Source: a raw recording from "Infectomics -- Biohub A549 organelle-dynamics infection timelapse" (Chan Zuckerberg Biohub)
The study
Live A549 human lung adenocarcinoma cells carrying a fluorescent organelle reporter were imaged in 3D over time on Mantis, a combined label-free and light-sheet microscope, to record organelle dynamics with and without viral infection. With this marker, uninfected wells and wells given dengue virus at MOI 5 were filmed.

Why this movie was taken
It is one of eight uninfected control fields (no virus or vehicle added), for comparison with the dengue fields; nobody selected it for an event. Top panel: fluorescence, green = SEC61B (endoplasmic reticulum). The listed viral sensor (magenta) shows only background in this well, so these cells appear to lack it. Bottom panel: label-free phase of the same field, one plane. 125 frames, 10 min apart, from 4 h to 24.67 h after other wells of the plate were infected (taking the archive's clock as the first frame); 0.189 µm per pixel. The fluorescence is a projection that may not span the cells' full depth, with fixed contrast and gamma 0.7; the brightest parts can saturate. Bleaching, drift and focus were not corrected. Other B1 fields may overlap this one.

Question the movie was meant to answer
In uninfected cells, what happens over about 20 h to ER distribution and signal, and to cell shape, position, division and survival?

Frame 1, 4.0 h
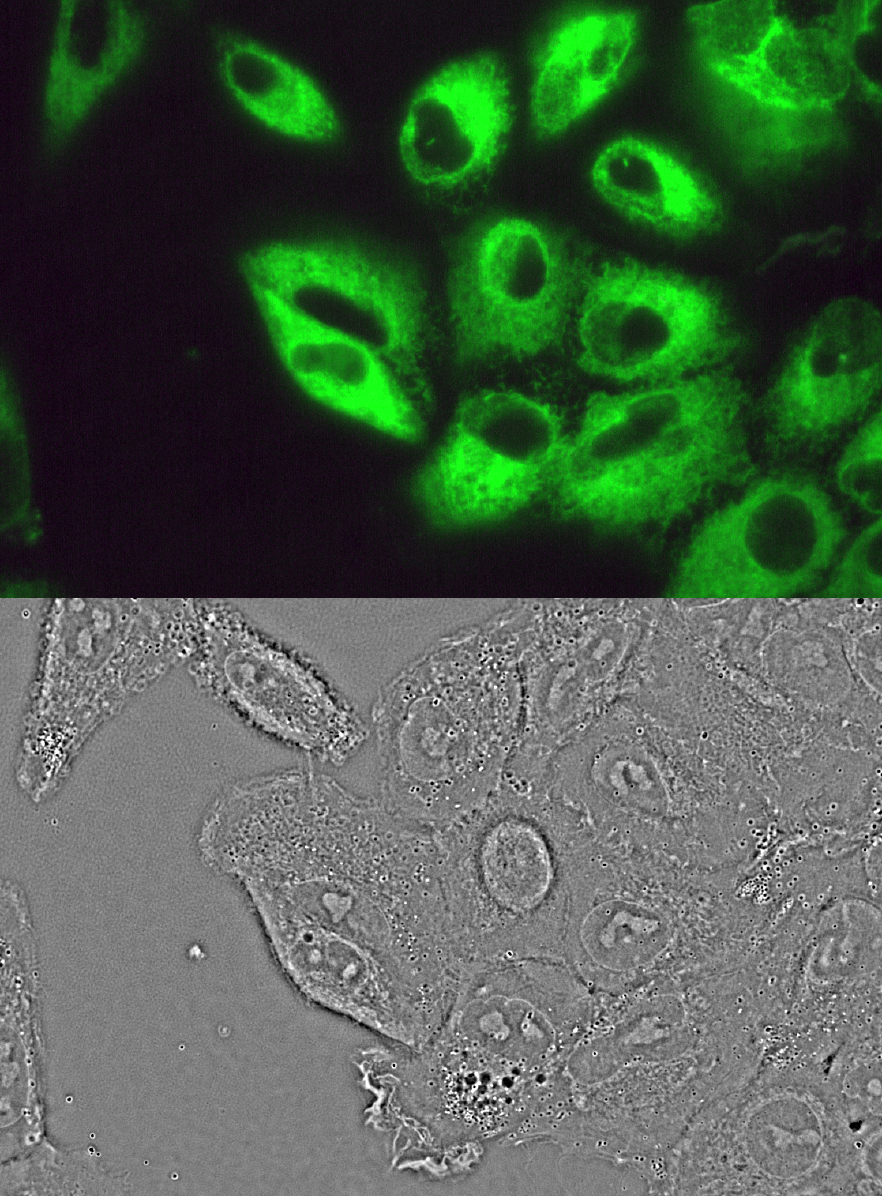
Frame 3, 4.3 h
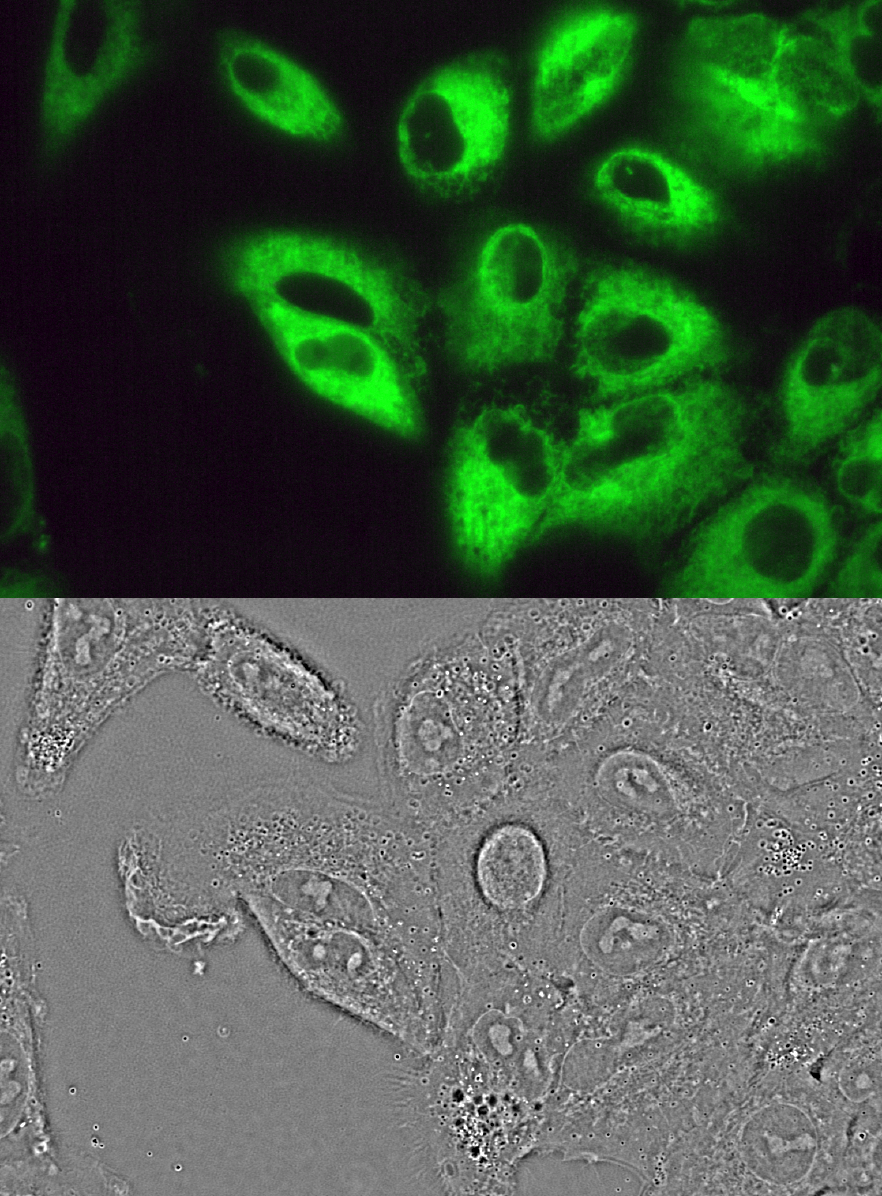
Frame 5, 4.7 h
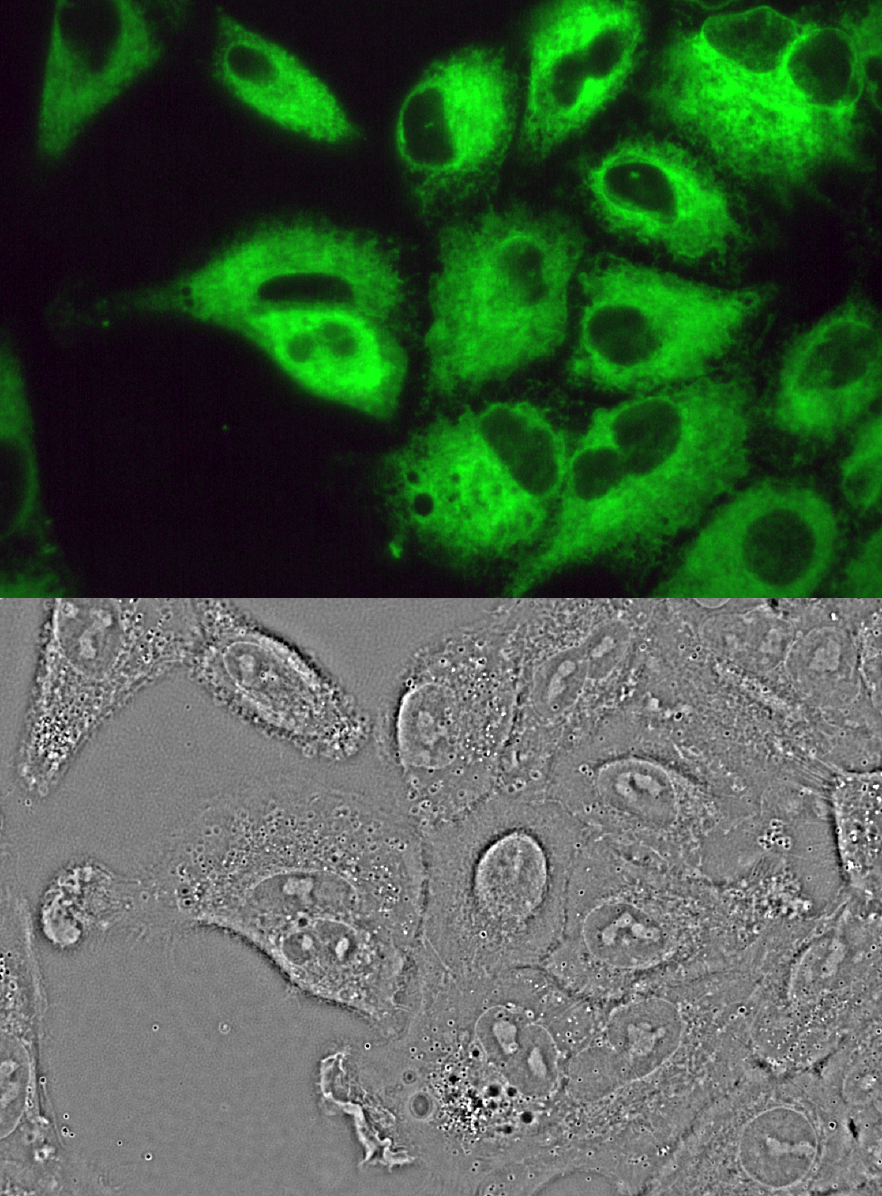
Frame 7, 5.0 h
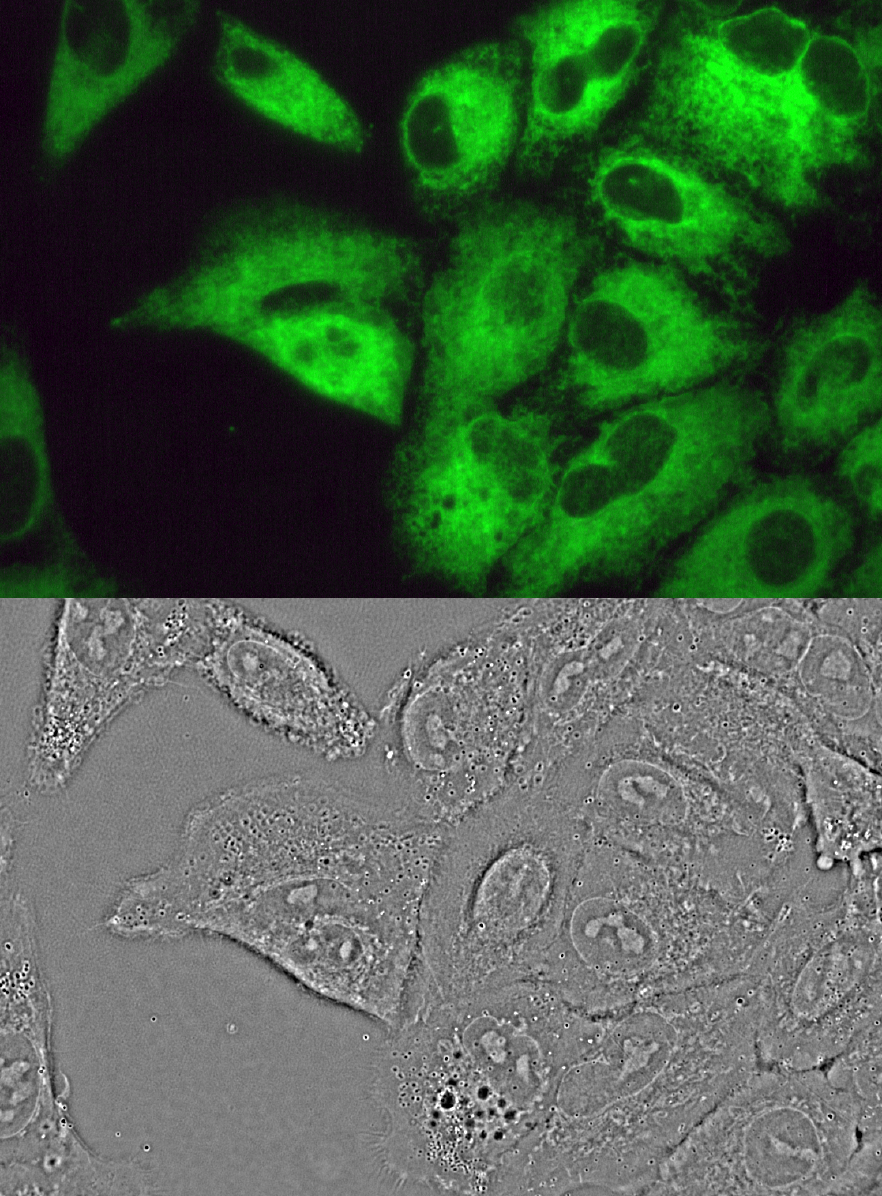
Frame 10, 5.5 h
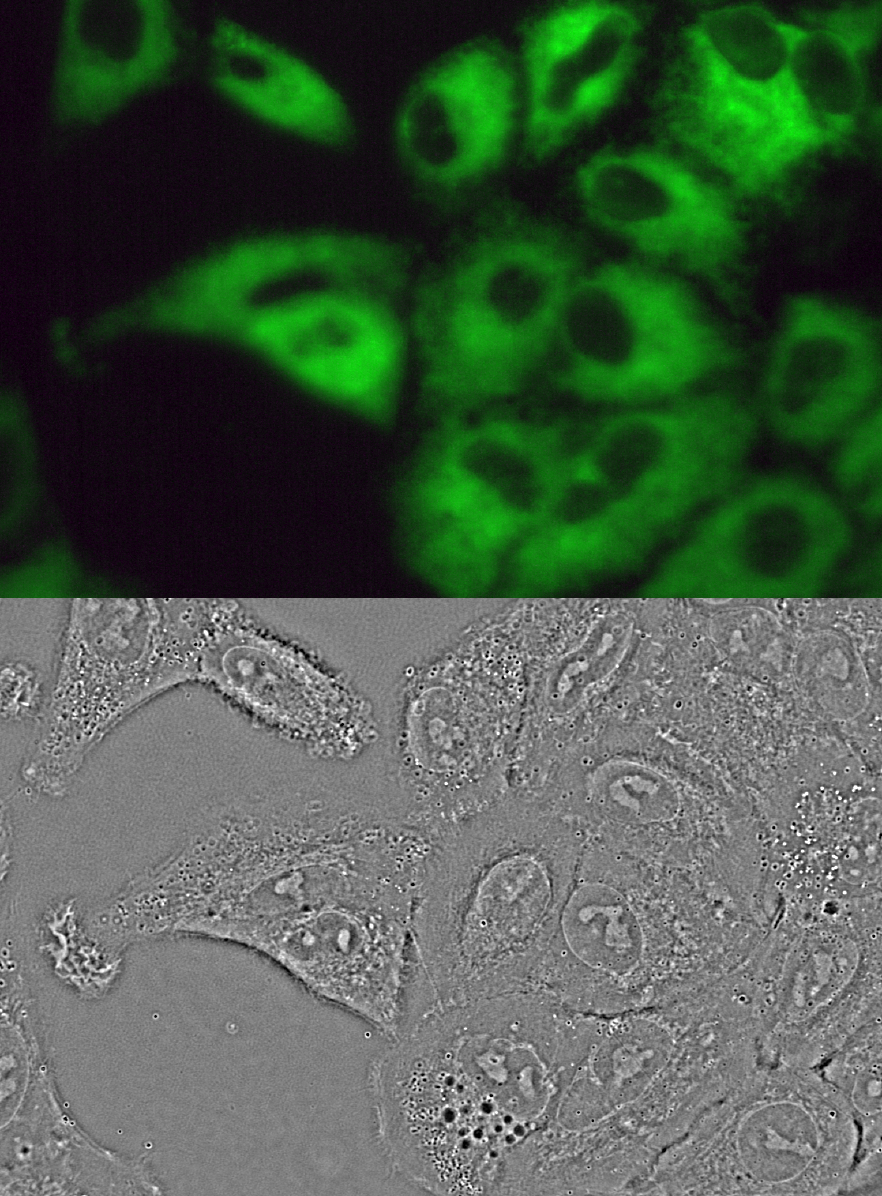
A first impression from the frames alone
A nucleus that looks prophase-like at the start returns to interphase and divides about 8 h later. From 4.0 to 4.7 h this nucleus is coarse-grained and sharply outlined in phase, without distinct nucleoli, while its SEC61B rim stays closed. By 6.3 h it has nucleoli and a clear rim, and the cell enters mitosis only at about 13 h. My notes rejected prophase because the cell did not divide, but a reversed early prophase would give the same outcome. In other cells, stress can send early prophase (antephase) back to G2. Transfer to the microscope or first light exposure could be that stress. This fits the absence of divisions early in the movie. A thick nucleus or a phase plane that missed the nucleoli would explain it more simply.

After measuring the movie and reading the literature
A raised cell flattens and its nucleoli appear
A nucleus that seemed about to divide at the start of the film showed no reliable sign of having begun division; more likely its cell was heaped up and its nucleoli came into view as it spread, but the 3D data needed to prove this were not available.

The decisive tests, a phase z-stack and a DNA label, could not be run. With what is here, the observation holds and the proposed prophase reversal is not supported.

At the start of this uninfected film one nucleus is sharply outlined, granular and without nucleoli, inside a closed SEC61B rim. Over about 1-2 h the outline softens and an elongated nucleolus emerges; the cell divides at about 13.5 h.

Its cell changes shape in the same period. ER is about threefold brighter near the nucleus than at the periphery in frames 1-3, and 1.5-1.7 in frames 5-9. ER over the nuclear core is 0.67-0.87 of the surrounding ring through frame 8, against 0.27-0.37 in the neighbour. Phase edge contrast falls from 110 in frame 4 to 51 in frame 9 while nucleolar signal rises. I infer a mound settling flat under a single recorded plane.

Comparison cells are few and divided. Of four raised, non-dividing cells viewed over time, two hid their nucleoli: one in B3, uncovered on flattening and covered again later, and one in this film, covered on thickening and undivided to the end. Two kept nucleoli visible. So a raised cell can look like this, but need not. In five of five real mitotic entries inspected, nucleoli faded without this haloed nuclear outline, and in the main cell the ER rim dented before breakdown.

Other results count against me. ER heaping returned to 2.0-2.4 in frames 16-18 with the nucleolus clear. Edge contrast climbed from frame 1 to 4 with little nucleolar change. Granularity is about 14-15 in frames 1-5, like later interphase and below the 21-26 around most of the cell's own mitosis, but two real prophases also stayed near 15, so texture cannot exclude weak condensation.

A general early block on division is contradicted by mitotic cells or new daughters in frames 1-4 of three of five other fields. None of three B1 fields has one that early, though one divides at frames 14-18, so stress particular to this well is not excluded.

The excerpted single phase plane could by itself produce the apparent loss of nucleoli. The partial-depth ER projection and a likely z-shift near frames 9-11 could exaggerate the ER change, but cannot make the phase change.

The nearest paper opened, PMC5007458, already describes reversal of early prophase or antephase under stress. The record reports nothing on this cell, and nothing is left as new. I give the thickness explanation about 75% and true reversal about 5%.

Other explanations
Reversed early prophase / antephase return (about 5%). For: nucleoli not visible, rim closed, later normal division; texture in two real prophases overlaps this cell's (cell C frames 68-69 and B1_000001 frames 11-12: mid-scale about 15, nucleolar signal 8.6-13.1), so weak condensation is not excluded; no B1 field shows a mitosis in frames 1-4. Against: granularity not raised although it rises at this cell's own mitosis; outline sharp and haloed, unlike 5 of 5 real entries; two non-dividing cells look the same.
Recent mitotic exit with nucleoli reforming (about 5%). For: compact cell regaining nucleoli resembles early G1. Against: no sister pair in view at frame 1, and division about 9 h later is short for a human cancer cell (established knowledge).
Transient nucleolar disassembly by stress (about 5%). Not tested; nothing specific for it, and it would not by itself explain the outline or ER change.
Pure focus or plane drift (about 5%). For: likely fluorescence shift near frames 9-11. Against: neighbours' nucleoli are sharp in phase from frame 1. The remaining 5% is unassigned.

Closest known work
Nearest opened: PMC5007458 (passages read). It says early-prophase or antephase cells were reported to revert to an interphase-like state under stress, citing earlier work and CHFR/p38; its antephase cells show no visible chromosome condensation, so antephase by that definition would not give a visibly prophase-like nucleus. Same: the proposed reversal. Differs: marker-defined cells and known damage; here no marker and no known stress. Nothing is left as new.
PMC2132863 (Rieder & Cole 1998, reversal in early but not late prophase): known only from its title in that reference list; not in the open collection.
PMC10338514 (passages read): HeLa nuclear area falls slightly at prophase and the envelope gains inward deformations toward breakdown; fluorescent envelope, no reversal.
PMC6912651 and PMC6679011 (search opening only): label-free tomography of mitotic chromosomes and of nucleoli.
PMC8730821 and PMC6726894 (search opening only): nuclear shaping and flattening; background for the favoured explanation.

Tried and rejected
Decisive tests not possible here: the full phase z-stack at frames 1-15 and a DNA or cyclin B1 label. Texture as a stand-alone test of condensation: rejected, because it rises at the main cell's mitosis but not in cell C frames 67-69 or B1_000001 frames 11-13. Nuclear area as a measure of flattening: by-eye sizes did not change clearly. Steady ER heaping as the cause: weakened, since heaping returned in frames 16-18. General early mitotic block: rejected for the dataset (mitosis or fresh daughters in frames 1-4 of 3 of 5 other fields), not excluded for well B1 (0 of 3 fields; one divides at frames 14-18). Focus drift as sole cause: rejected for phase. Measurement centres were placed by hand and interpolated; cells for comparison were found by eye, so counts are small and not random.

